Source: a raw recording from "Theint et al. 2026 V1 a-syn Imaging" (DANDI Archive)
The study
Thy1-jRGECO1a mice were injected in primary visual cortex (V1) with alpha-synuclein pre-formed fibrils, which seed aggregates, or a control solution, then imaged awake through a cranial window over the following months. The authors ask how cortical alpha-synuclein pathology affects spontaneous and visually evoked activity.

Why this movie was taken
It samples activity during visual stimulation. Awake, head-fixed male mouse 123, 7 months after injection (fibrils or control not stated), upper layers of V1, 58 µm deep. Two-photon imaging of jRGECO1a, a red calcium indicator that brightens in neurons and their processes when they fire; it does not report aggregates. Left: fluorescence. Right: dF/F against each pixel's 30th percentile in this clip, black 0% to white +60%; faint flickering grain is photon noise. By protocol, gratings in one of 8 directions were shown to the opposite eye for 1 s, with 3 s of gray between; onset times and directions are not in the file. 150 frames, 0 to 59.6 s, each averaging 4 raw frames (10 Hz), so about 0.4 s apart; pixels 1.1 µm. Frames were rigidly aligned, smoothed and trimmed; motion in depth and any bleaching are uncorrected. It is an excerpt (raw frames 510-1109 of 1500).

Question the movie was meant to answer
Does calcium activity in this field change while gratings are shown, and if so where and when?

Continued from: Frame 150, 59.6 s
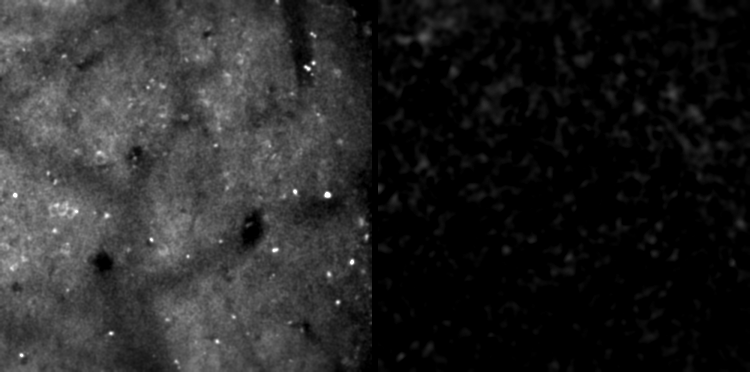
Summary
In this upper V1 plane, jRGECO1a reports calcium entering the dendrites, axons and probably a few small superficial cell bodies of mainly excitatory neurons. Activity has two layers: weak, shared neuropil rises, probably many unresolved processes, and stronger events in single neurons that start and stop at different times.

The first shared bout is the largest, about 15% at 1.6 s, with calcium in a trunk-like dendrite and its branches that fires again at 6.8, 11.6 and 33.2 s. Broad rises recur near 5.2, 9.6, 12.0, 13.2, 17.6, 21.6, 25.6, 29.2, 33.2, 37, 41.6, 44.4, 46.8, 49.2, 52.0 and 56.8 s. Between and within them single neurons fire, including strong events at 6.8, 14.8, 24.0 and 25.6 s, a local group at 32.0 s and repeated events in the puncta-cluster cell. Field-wide lulls reach 8–9% below baseline at 36.0, 38.8 and 58.0 s. Steady puncta keep their contrast and fine structure stays sharp in them, so a brief drop in ongoing neuropil activity is more likely than depth motion.

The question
Probably yes, for the neuropil. Averaged over fifteen 4 s cycles, its signal peaks about 3% above its mean 1.2–1.6 s into each cycle counted from the clip's start, in all parts of the field, and falls about 2% below it roughly a second later. Shifting the cycles at random matches this only about 3 times in 1000. Three other grating recordings, one from this mouse, also repeat every 4 s, while two spontaneous recordings, one from this mouse at a greater depth, do not. Visually driven neuropil responses to gratings are known in mouse V1 [PMC5519560]. A few single neurons share the rhythm, including the third element of the first bout and the ring above the vessel-side element. Rises at 12.0, 24.0, 44.4, 46.8 and 52.0 s fall outside it and may reflect arousal or spontaneous input. Onset times are missing, so the response cannot be assigned to grating rather than gray, nor to a direction, and no effect of fibrils can be judged. Vessel lumens brighten far less than neuropil, so stray screen light is an unlikely source.

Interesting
1. The right-edge element tends to fire about a second before the neuropil peak of the 4 s cycle. The two could respond to different phases of the stimulus, such as onset and offset, or to different inputs. Confidence is moderate to low. Recording screen onsets with the frames would decide.

2. The element near the small vessel at the upper edge peaks near 9.6, 25.6, 41.6 and 57.2 s, almost exactly 16 s or four stimuli apart. If the eight directions ran in a fixed order, this would fit a neuron tuned to one orientation. Confidence is low, since it is one of many elements examined and also fires at other times. The stimulus order would test it.

3. The upper-left and vessel-side elements fire together in the first bout but separately at 6.8 and 14.8 s, each filling its own process, so they are probably two neurons with shared input. Several nearby elements are rings about 10 µm across, either small cell bodies with unlabeled nuclei or dendrites in cross-section. Confidence is moderate. A z-stack with tracing and staining for neuronal markers would decide.

